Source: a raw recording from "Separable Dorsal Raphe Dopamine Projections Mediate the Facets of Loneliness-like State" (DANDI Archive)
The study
The authors image central amygdala neurons in freely moving DAT-Cre mice to ask how dorsal raphe dopamine input and 24 h of social isolation affect the way these neurons represent social and non-social stimuli. Dopamine neurons express red-light-gated ChrimsonR or, as control, tdTomato.

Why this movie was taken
It is one of many sessions (group-housed with or without red light, or isolated), not chosen for its content. Male C398 (dominant rank, ChrimsonR) is group-housed, in a session with red light on dopamine axons in the amygdala. One-photon miniature microscope, GRIN lens; neurons express GCaMP7f and brighten when active. Left: spatially filtered fluorescence. Right: each pixel minus its 25th percentile in this clip, so decreases below baseline are mostly hidden. An outer ring is the lens rim and can flicker with motion; dark halos round active cells come from the filter. The clip is 59.7 s, 200 frames about 0.3 s apart (each averaging 6 raw frames), starting 7.0 min into a 16 min three-chamber test, in the phase with a juvenile mouse and an object present. Approach and light-pulse times are not given; scale is unknown; the authors motion-corrected the movie.

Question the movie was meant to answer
How does the activity of central amygdala neurons vary over time and across the field in this session?

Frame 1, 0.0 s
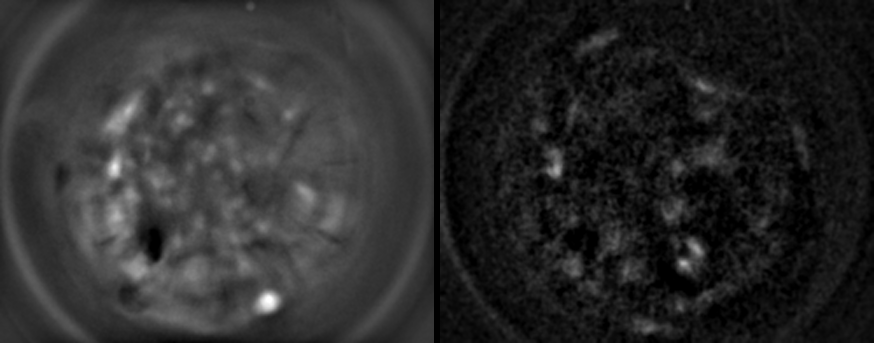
The central amygdala is a mostly GABAergic nucleus whose neurons inhibit one another and project to brainstem and hypothalamic targets, helping turn sensory and social information into approach, avoidance and arousal. Its dorsal raphe input releases dopamine, which acts through slow G-protein-coupled receptors; other work shows these axons can also release glutamate, so red light on ChrimsonR could have both fast and slow effects. Spiking opens voltage-gated calcium channels, and GCaMP7f brightens as calcium enters, then fades over roughly a second or less as it is cleared. The session asks how this population behaves while a male can visit a juvenile or an object.

At this moment activity is sparse and scattered: a close pair of cells or processes and one cell near the edge of the tissue stand clearly above their own baseline, several others are weakly raised, and most are near rest. One weakly raised profile has a dim centre, perhaps a soma with its nucleus excluding the sensor. The brightest cell in the filtered view barely exceeds baseline, so its brightness is sustained, from tonic firing or heavy sensor expression. Thin dark lines are probably vessels. One frame cannot separate rising from decaying transients, or reveal behaviour or light state.

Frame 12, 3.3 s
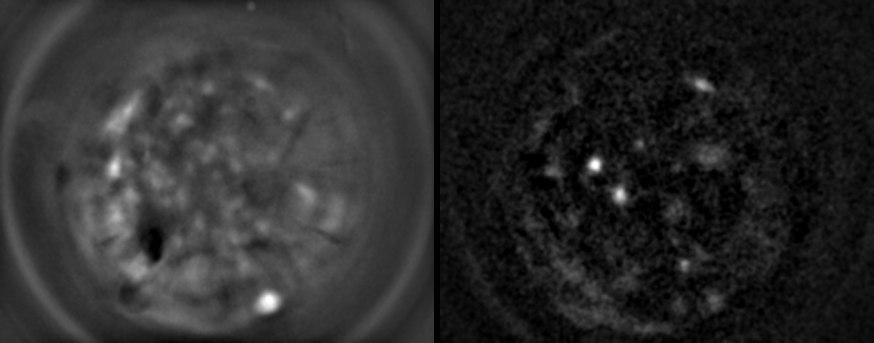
The active set is changing hands: two neighbouring neurons near the middle of the nucleus start firing while the pair active at the start winds down. One new cell begins to rise at about 1.2 s and peaks near 2.4 to 2.7 s; its neighbour follows roughly 0.6 s later and is strongest at 3.3 s, when it stands furthest above baseline. Climbs of more than a second are slow for GCaMP7f, which responds to brief spiking within a fraction of a second, so each is probably firing a train whose calcium adds up. The stagger could reflect a shared input reaching cells of different excitability, or coincidence. Their overlap argues against strong mutual silencing at this moment.

The earlier pair fades unequally over 2 to 3 s: one falls to about a third of its starting signal while the other drops little, so their firing probably tapered separately. An elongated profile farther off brightens further and stays active throughout. Most other cells stay quiet, which makes a field-wide light or arousal response unlikely here. The cell at the tissue edge dims but shifts shape, so residual motion may contribute.

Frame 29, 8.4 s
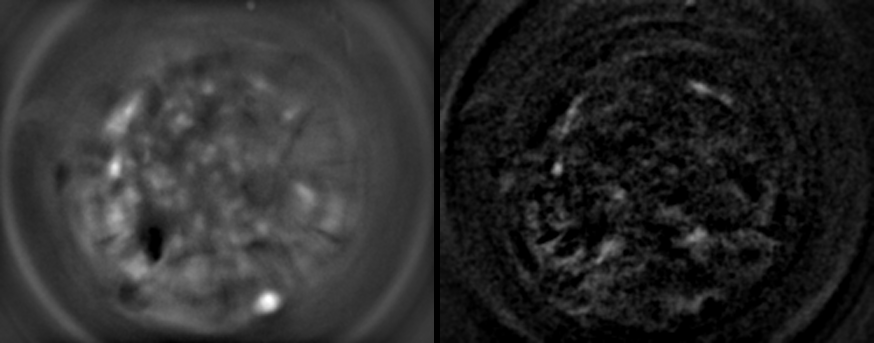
The two neurons wind down and only small, scattered events replace them, so the visible part of the nucleus falls back toward rest. The neuron that started later and was brightest at 3.3 s halves in a little over 2 s and holds about a third of its peak at 6.6 s; its partner, which began first, takes about 3 s to halve and is still partly raised at 8.4 s. Decays lasting seconds outlast GCaMP7f's own (a half-decay near 0.3 s in mouse cortex [PMC10060165]), so firing probably tapered separately in each cell, though slow calcium clearance after a train could add to this. Their close onsets therefore need not mean a shared drive throughout.

A third cell near the middle fires a brief burst, up at 5.4 s, strongest at 5.7 s and mostly gone by 6.6 s, and a compact lower-middle neuron begins a weak rise from about 7.2 s. Both overlap the waning pair, so these frames give no sign that one cell silences another; fading excitation is the simpler account, but inhibition from unseen cells remains possible.

The new streaks and patches at 8.4 s are not secure activity, because bright and dark edges at vessels and the lens rim indicate tissue movement.

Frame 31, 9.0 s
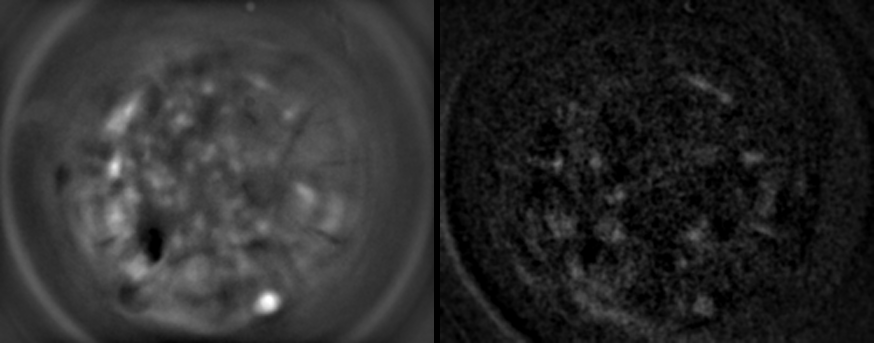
Most visible neurons stay near rest while the tissue shifts again, probably because the mouse moved its head or body. Most streaks along vessels at 8.4 s weaken by 8.7 s and are largely gone at 9.0 s, while the raised part of the lens rim changes sides. That supports the earlier caution: much of the apparent activity at 8.4 s was displacement, not calcium.

The compact lower-middle neuron stays moderately raised through the shift. Because it began to brighten at about 7.2 s, before the movement, slow weak firing is the likelier reading. A small profile on the side with the thin vessels is clear at 8.7 s and already dimmer at 9.0 s. It could be a brief burst, but its timing within the movement leaves this unsettled. The elongated profile thins and its brightest part moves from one end to the other, so motion probably contributes to its signal too. Nothing here suggests a coordinated population response.

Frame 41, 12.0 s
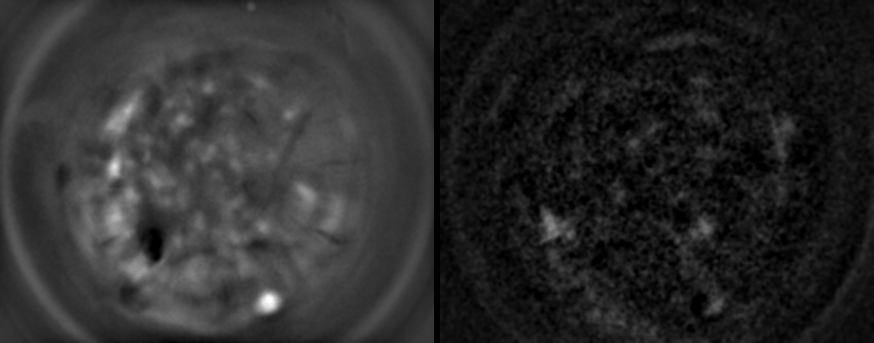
The nucleus stays mostly quiet, but two places behave independently: one neuron declines from a weak, slow rise while a broader patch brightens. The compact lower-middle cell that began to rise before the last movement is strongest at about 9.3 to 9.6 s and then declines slowly, still at roughly half its strength at 12.0 s. A modest rise and fall spread over several seconds fits low-rate firing better than a short burst. At 12.0 s a source right beside it steps up, so a neighbouring cell may be starting to fire.

The patch beside the large dark body builds from about 9 s and keeps brightening to 12.0 s, across changes in the lens-rim pattern, so sustained firing or summed calcium in several overlapping cells or processes is plausible. Its straight edges suggest vessels crossing it, and a slow focal shift could contribute.

A spot near the tissue edge opposite appears at 11.1 s and smears by 12.0 s, while another patch below the dark body is distinct only at 9.9 s; either could be motion. The elongated profile fades. This local, staggered activity gives no sign of a shared response to light or a social stimulus.

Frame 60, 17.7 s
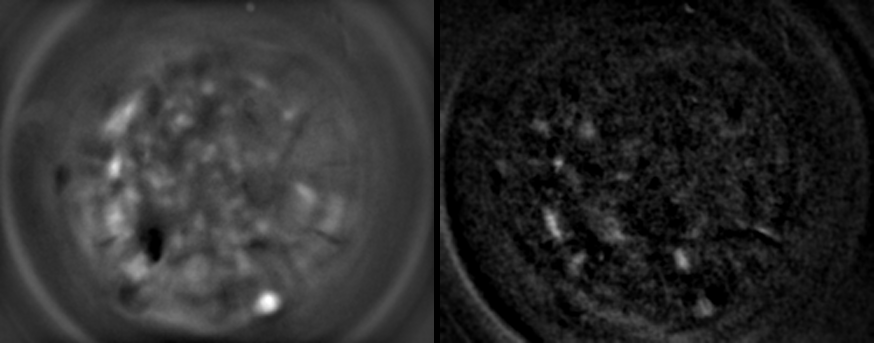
One neuron beside the large dark body fires the strongest burst since the pair at 3.3 s, while its neighbours keep their own timing. It is absent at 12.0 s, weak at 12.9 s and strongest from 13.5 to 14.1 s, then halves in about 2.4 s and fades over some 4 s. A decay that long outlasts GCaMP7f's response to brief spiking, so firing probably tapered, though slow calcium clearance after a train could add to it.

The broader patch next to it stays raised and narrows, supporting sustained activity; the two overlap with no sign of mutual silencing. The lower-middle cell stays moderately active to about 17 s, and an upper-middle cell rises from about 12.0 s, peaks near 12.9 s and then declines over several seconds. Two weak cells toward the upper edge appear by 15.9–16.8 s and persist.

A lower neuron, at the position of one of the pair active when the clip began, steps up within 0.3 s at 17.1 s and peaks at 17.4 s. Bright vessel and rim edges show movement only at 17.7 s, so this onset is a calcium burst rather than displacement. Recruitment remains local and staggered.

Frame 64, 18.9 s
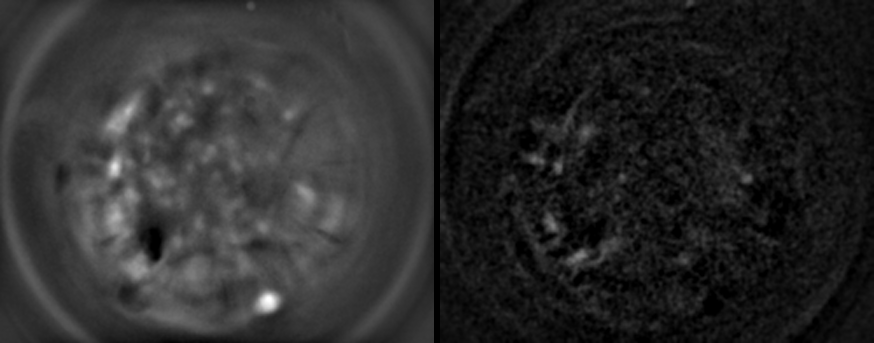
The visible population winds down again, and the lower neuron that fired at 17.1 s ends its brief burst. It stays in place after the vessel and rim edges weaken at 18.3 s, has lost half its signal by about 18.6 s and is near baseline by 18.9 s. A fade of about a second is among the fastest seen here and is what GCaMP7f would show soon after firing stops.

The narrowed patch beside the large dark body dims more gradually, consistent with tapering sustained activity, while the profile just below that body and the two weak cells toward the upper edge persist. These different time courses again suggest separate drives rather than one shared shut-off.

The diffuse haze on the dark body's other side disappears with the movement edges, so it was probably displacement. Movement returns at 18.9 s, making the streak by the dark body and the new spot on the vessel side insecure.

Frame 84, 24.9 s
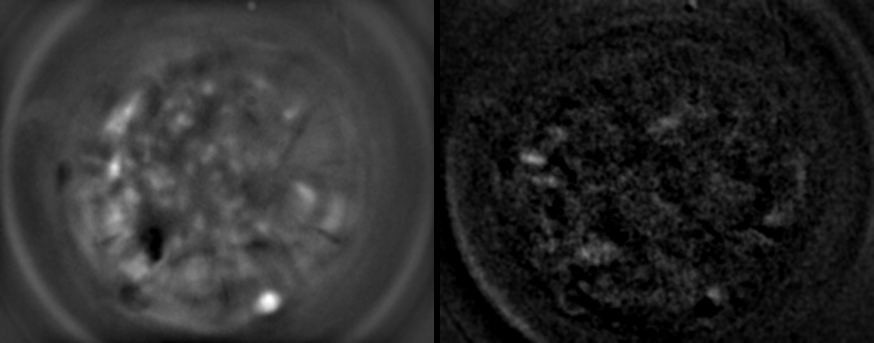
The visible population stays close to rest, and no neuron fires a burst like the one at 13.8 s. In the calmer moments, at 21.0, 22.8 and 24.0 s, only weak local signals remain. The narrowed patch beside the large dark body is still raised at 22.8 s, faint at 24.0 s and hard to find at 24.9 s. If it is the same source that rose near 10.5 s, a decline this long fits slowly tapering firing far better than the sensor's own decay, though focal drift could contribute.

The profile just below the dark body strengthens with movement at 18.9 and 21.9 s but nearly vanishes at 22.8 and 24.0 s, so I was too quick to call it persistent activity.

At 24.9 s several patches brighten together, including two near the tissue edge and one in the upper middle. Rim and vessel edges brighten too, so this could be displacement, and it is not yet evidence of shared recruitment by light or a social cue.

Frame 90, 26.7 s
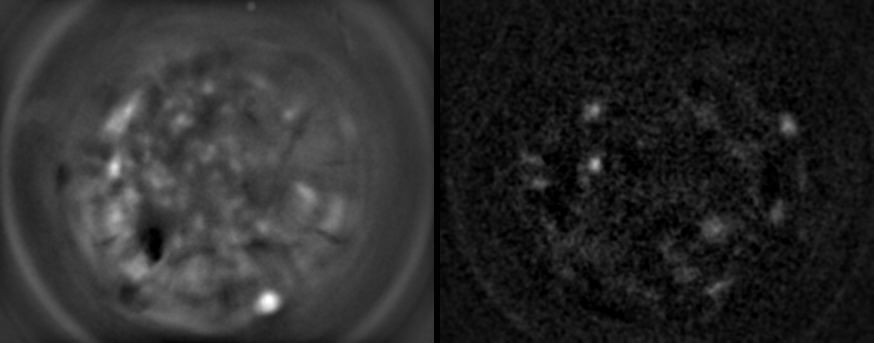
Several separated neurons now start firing within about 0.6 s of each other, the first clustered onset in this clip that looks like activity rather than movement. By 25.8 s the rim and vessel edges have calmed, and the patches beside the dark body and in the upper middle have faded, so they were probably displacement. A small upper-middle cell then flashes, peaking at 25.8 s and mostly gone by 26.7 s, which fits a brief burst, and the lower neuron that fired at 17.1 s is weakly raised at the same time.

From 26.1 to 26.4 s a compact neuron left of centre, a cell near the vessel-side edge and a broader lower source rise, all stronger at 26.7 s, when a cell above the first joins. The left-of-centre neuron is the one that peaked at 3.3 s, so its excitation can return without its former partner, which stays silent. Such close onsets suggest shared excitation or release from common inhibition, though chance remains possible. Rises over about half a second to a second fit synaptic input better than dopamine's slow signalling alone, but neither light nor a social cue can be assigned. Most neurons stay quiet, so recruitment is selective. The streak near the brightest cell may still be motion.

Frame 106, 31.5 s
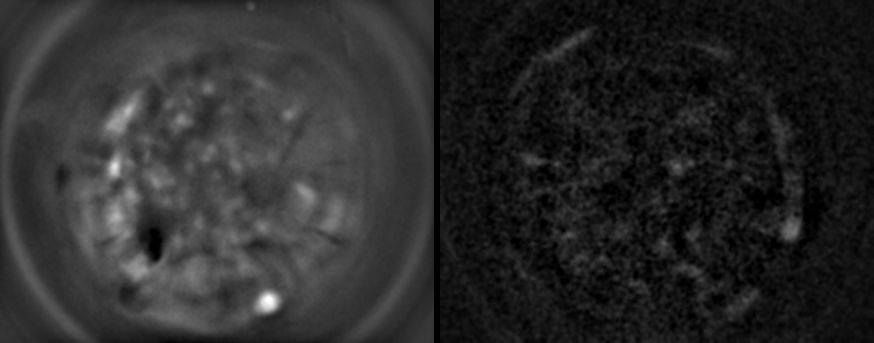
The clustered recruitment breaks up: the neurons that rose together run down at different rates, and other cells take turns rather than the group firing again. The cell above the left-of-centre neuron falls to about half by 29 s, and the broader lower source weakens a little sooner. The left-of-centre neuron peaks at 27.3 s, halves by about 29 s and still keeps roughly a third of its peak at 30.6 s. Such unequal endings fit a brief common drive followed by cell-specific firing, though they do not rule out a chance onset.

Beside the weakening lower source, a compact cell appears by 27.6 s, is clearest at 29.1 s and nearly fades by 31.5 s. This handover could reflect local inhibition, but staggered excitation explains it equally well. A small lower-middle cell is distinct only around 29.1 s, a probable brief burst, and a central neuron rises by 30.6 s and is already dimmer at 31.5 s.

Rim arcs signal movement at 31.5 s, so the bright spot at the vessel-side edge is not secure activity.

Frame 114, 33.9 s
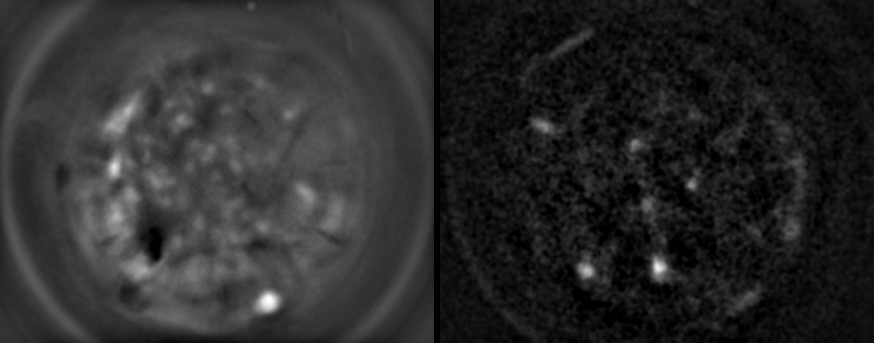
Recruitment picks up again: one neuron starts alone, then several separated cells join within about 0.3 s, a second clustered onset about 7 s after the one at 26.4 s. From about 31.8 s, during a movement, a compact neuron just below the dark body begins to rise; it peaks at 33.3 s and is only slightly dimmer at 33.9 s. Staying put after the movement streaks clear, it is probably firing a train. It lies about one cell width from the neuron that burst at 13.8 s, so it is probably a neighbour rather than that cell again.

At 33.6 s a lower-middle cell, weaker upper-middle and central cells and a profile near the tissue edge appear together, most of them stronger at 33.9 s, without fresh vessel streaks. The central neuron active at 31.5 s fades as a cell beside it rises. Shared excitation or release from inhibition is plausible for the later group, but the first neuron's lead of nearly 2 s suggests its own drive. The profile at the tissue edge, beside a persistently bright cell, is less secure. Most of the nucleus remains quiet.

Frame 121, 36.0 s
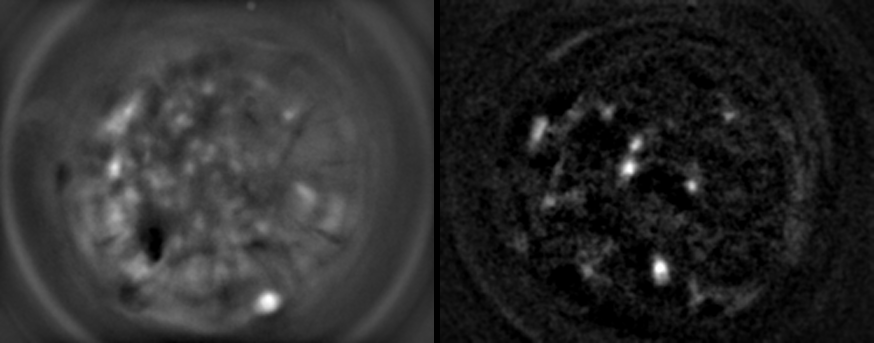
The second cluster becomes sustained firing: the lower-middle, upper-middle and central neurons that joined at 33.6 s stay active together for more than 2 s. The lower-middle cell shoots up fastest, peaks at 34.5 s and has already lost about a quarter of its signal by 36.0 s, while the other two climb more slowly to about 35.7 s. A climb of 2 s needs continued spiking; the lower-middle cell's slow decline could be tapering firing or slow calcium clearance after a dense burst. Persistent excitation, prolonged disinhibition or slow dopamine modulation could all support the longer climbs.

Membership still changes. The neuron below the dark body, which led the group, fades to a trace, and the dim central cell disappears by 35.4 s. Just below the upper-middle neuron, a neighbour appears at 35.4 s and is stronger than it by 36.0 s; their overlap argues against strong mutual silencing. By 36.0 s a compact cell toward the upper edge is also rising.

The profile at the tissue edge persists, making real activity more plausible, but it elongates and reorients, so motion or an adjacent source may contribute. Faint streaks and diffuse patches at 36.0 s probably reflect renewed movement.

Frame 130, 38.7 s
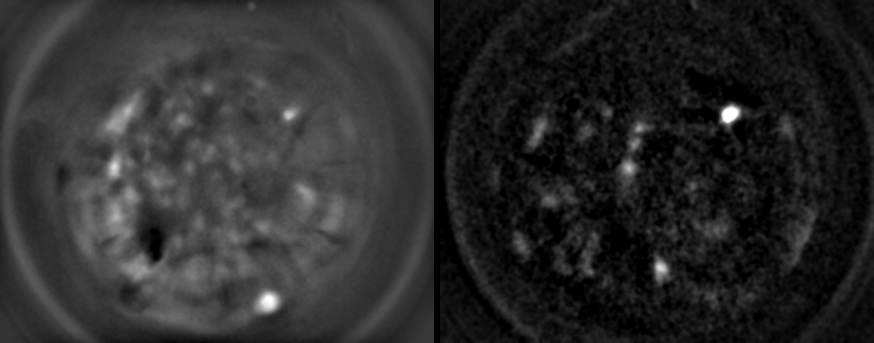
One neuron beside the thin vessels on the far side of the nucleus now fires the strongest event of the clip so far, just as more of its distant neighbours join and the second cluster tapers off. It begins to rise at 36.0 s and climbs steadily, passing half of its 38.7 s level by about 37.2 s and still brightening at 38.7 s. It stays compact while the rim pattern changes, so this is activity rather than displacement. A steady climb of nearly 3 s fits a sustained train of spikes whose calcium adds up. The dark area beside it is expected from the filter and does not show silenced neighbours.

Its onset is not isolated. The neighbour below the upper-middle neuron peaks at about 36.3 to 36.6 s, the cell toward the upper edge peaks at 36.6 s, and a small cell between the vessels and the centre flashes at 36.9 to 37.2 s. Staggered excitation over about 1.5 s would explain this.

The central neuron falls to about a third of its peak by 38.7 s, while the lower-middle cell and the upper-middle pair decline more slowly. Inhibition from the newly active neuron could contribute, but the long overlap and unequal declines fit separately waning excitation just as well. In line with the pair, a third profile steps up at 38.4 to 38.7 s, a new onset rather than motion.

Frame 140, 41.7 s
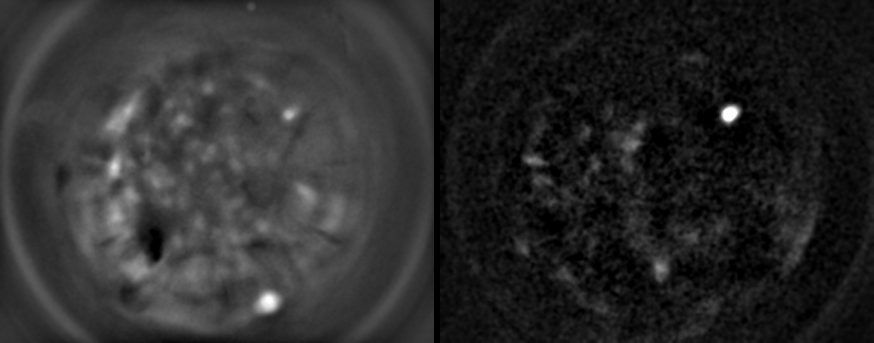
The vessel-side neuron reaches its peak at 39.3 s and then starts a slow, smooth decline, while the second cluster runs down. Having climbed for just over 3 s, its calcium falls to about three quarters of the peak by 41.7 s; it only looks steady where the display saturates. No renewed rise interrupts the decline, so firing probably weakened soon after the peak, with slow calcium clearance after a heavy load stretching the tail; a smoothly waning spike train would look similar. Its neighbours do not follow this course, which argues against a uniform field-wide drive.

The profile that stepped up at 38.7 s, in line with the upper-middle pair, peaks at about 39.0 s and then halves in roughly 2 s, as a short burst would. The row could be adjacent somata or parts of one process. All three fade to a diffuse trace by 41.7 s, while the lower-middle cell declines more slowly and remains raised.

The dark patch beside the vessel-side neuron shrinks as that cell dims, as a filter halo should, so it is no evidence of silenced neighbours. Streaks at the opposite tissue edge are not secure activity.

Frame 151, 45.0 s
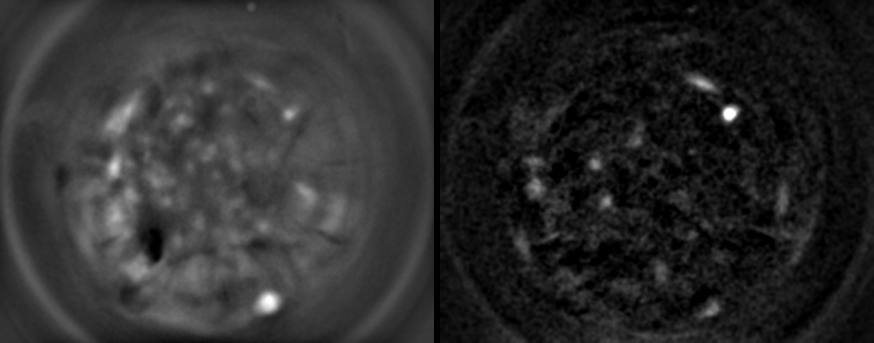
A third small cluster of neurons fires together and then runs down, while the vessel-side neuron's calcium keeps falling, to a little over half its peak by 45.0 s. By 42.3 s a compact neuron left of centre has lit up, the upper-middle neuron has brightened again and a source beside the lower-middle cell has risen. All three are strongest near 42.6 to 42.9 s and down to roughly half by 45.0 s. The left-of-centre neuron is the one active at 3.3 and 27.3 s, and the other two spots also brightened around its 26 to 28 s event, though less tightly. A partly recurring group makes shared excitation or disinhibition more plausible, but three uneven intervals do not establish a rhythm.

A neuron just below the left-of-centre cell rises from about 43.5 s as that cell declines; their overlap makes simple mutual silencing unlikely. The elongated profile beside the vessel-side neuron climbs from about 41.7 s to 45.0 s while the rim pattern changes. It lies where the elongated profile of the clip's opening seconds did, favouring repeated activity in one process or out-of-focus cell, although drift could contribute. Edge patches at 45.0 s accompany movement and are insecure.

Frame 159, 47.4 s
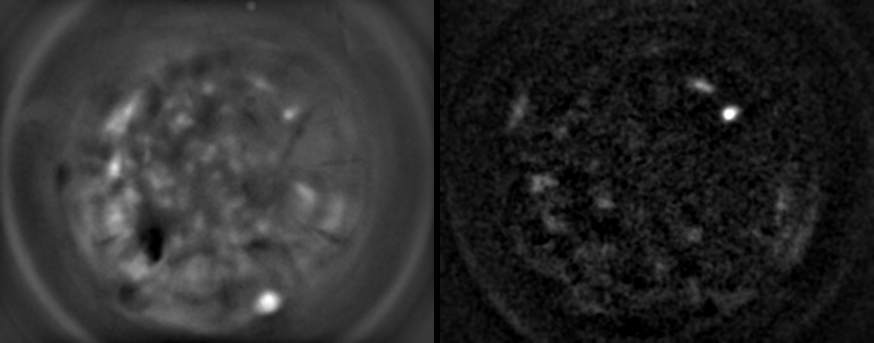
The third cluster finishes running down and no new group replaces it, leaving the fading vessel-side neuron as the only strongly raised cell. The left-of-centre neuron falls to about a fifth of its peak by 47.4 s, and the upper-middle one is faint by 45.9 s. The neuron just below holds a moderate level from 45.0 to about 46.8 s and only then dims, so its firing was probably sustained by its own input after its neighbour stopped. The lower-middle cell tapers too, and the source on its vessel side is still weakly raised from its rise at 42.3 s.

The vessel-side neuron is down to a little under half its peak, so it is clearly decaying, at a half-time of about 7 s; it still looks very bright only because its event was so large. Its elongated neighbour also stays raised but reached its maximum more than 5 s later, so the two are not strictly locked together.

One patch at the opposite tissue edge survives changes in the rim, making some real activity there plausible, although its changing shape still suggests motion. The patch beside the brightest resting cell vanishes by 45.9 s, as displacement would.

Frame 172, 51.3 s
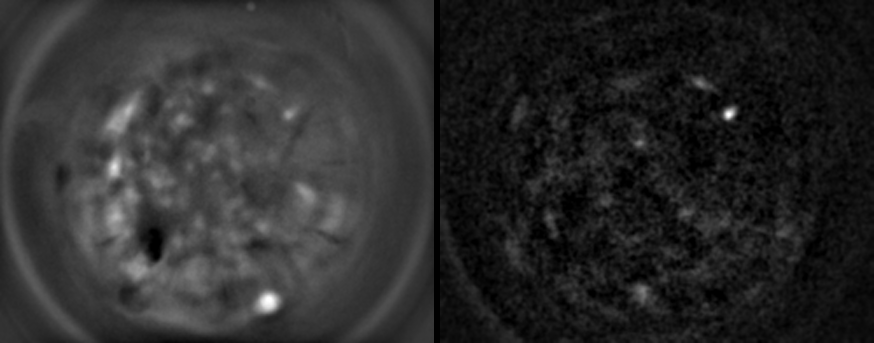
The nucleus stays near rest around the vessel-side neuron, whose calcium continues its smooth decline to about 30% of peak by 51.3 s. A fall this steady, with no renewed rise, fits slow calcium clearance, waning drive or spike adaptation.

Just below it, another neuron fires a brief burst: absent at 47.4 s, it is bright at 48.0 s, weaker through 49.2 s and essentially gone by 50.1 s. It is at the same place as the cell that flashed at 36.9 to 37.2 s. Its abrupt rise and half-decay of about 1.2 s approach GCaMP7f's own response to brief spiking, unlike its neighbour's prolonged event. The burst arriving while the neighbour is still raised gives no sign of strong silencing, although calcium outlasts spiking.

The cell below the left-of-centre neuron stays weakly raised, so its calcium did not clear after 47.1 s. At 51.3 s a lower source and weaker upper-middle and central profiles appear together. They could be a fourth clustered onset, but one frame cannot establish it.

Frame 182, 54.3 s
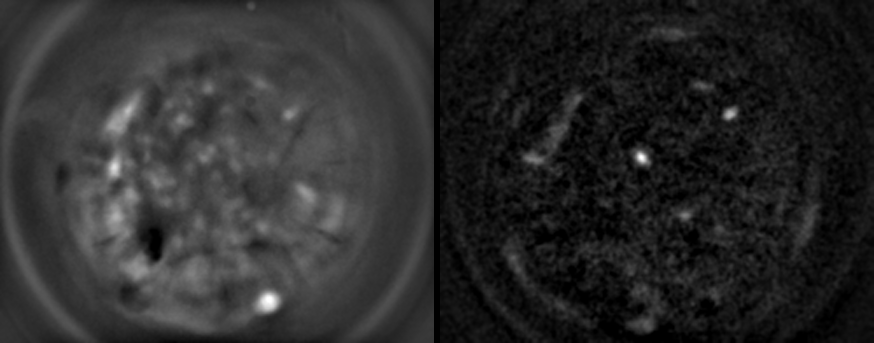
One neuron in the upper middle of the nucleus fires abruptly, while the vessel-side neuron's calcium keeps falling. The new cell is weak at 53.7 s, strong at 54.0 s and the strongest above baseline at 54.3 s, a rise fast enough for a dense burst of spikes. It sits just below the profile that was weakly raised at 51.3 s but about a cell width from the neighbour that joined at 35.4 s, and it stayed dark during that event, so it is a different neuron. It matches the position of the cell that fired briefly at 5.4 to 5.7 s.

The possible fourth cluster gains partial support. The lower and central sources strengthen to about 51.9 s and stay in place, but the upper-middle profile fades within a second and the lower source falls to about half by 54.3 s. The central cell alone stays steadily raised, so any shared drive was weak and brief.

The vessel-side neuron is down to about a fifth of its peak, and its elongated neighbour weakens too. The streaks flanking bright resting structures at the opposite tissue edge accompany brightening rim arcs, so displacement probably explains them.

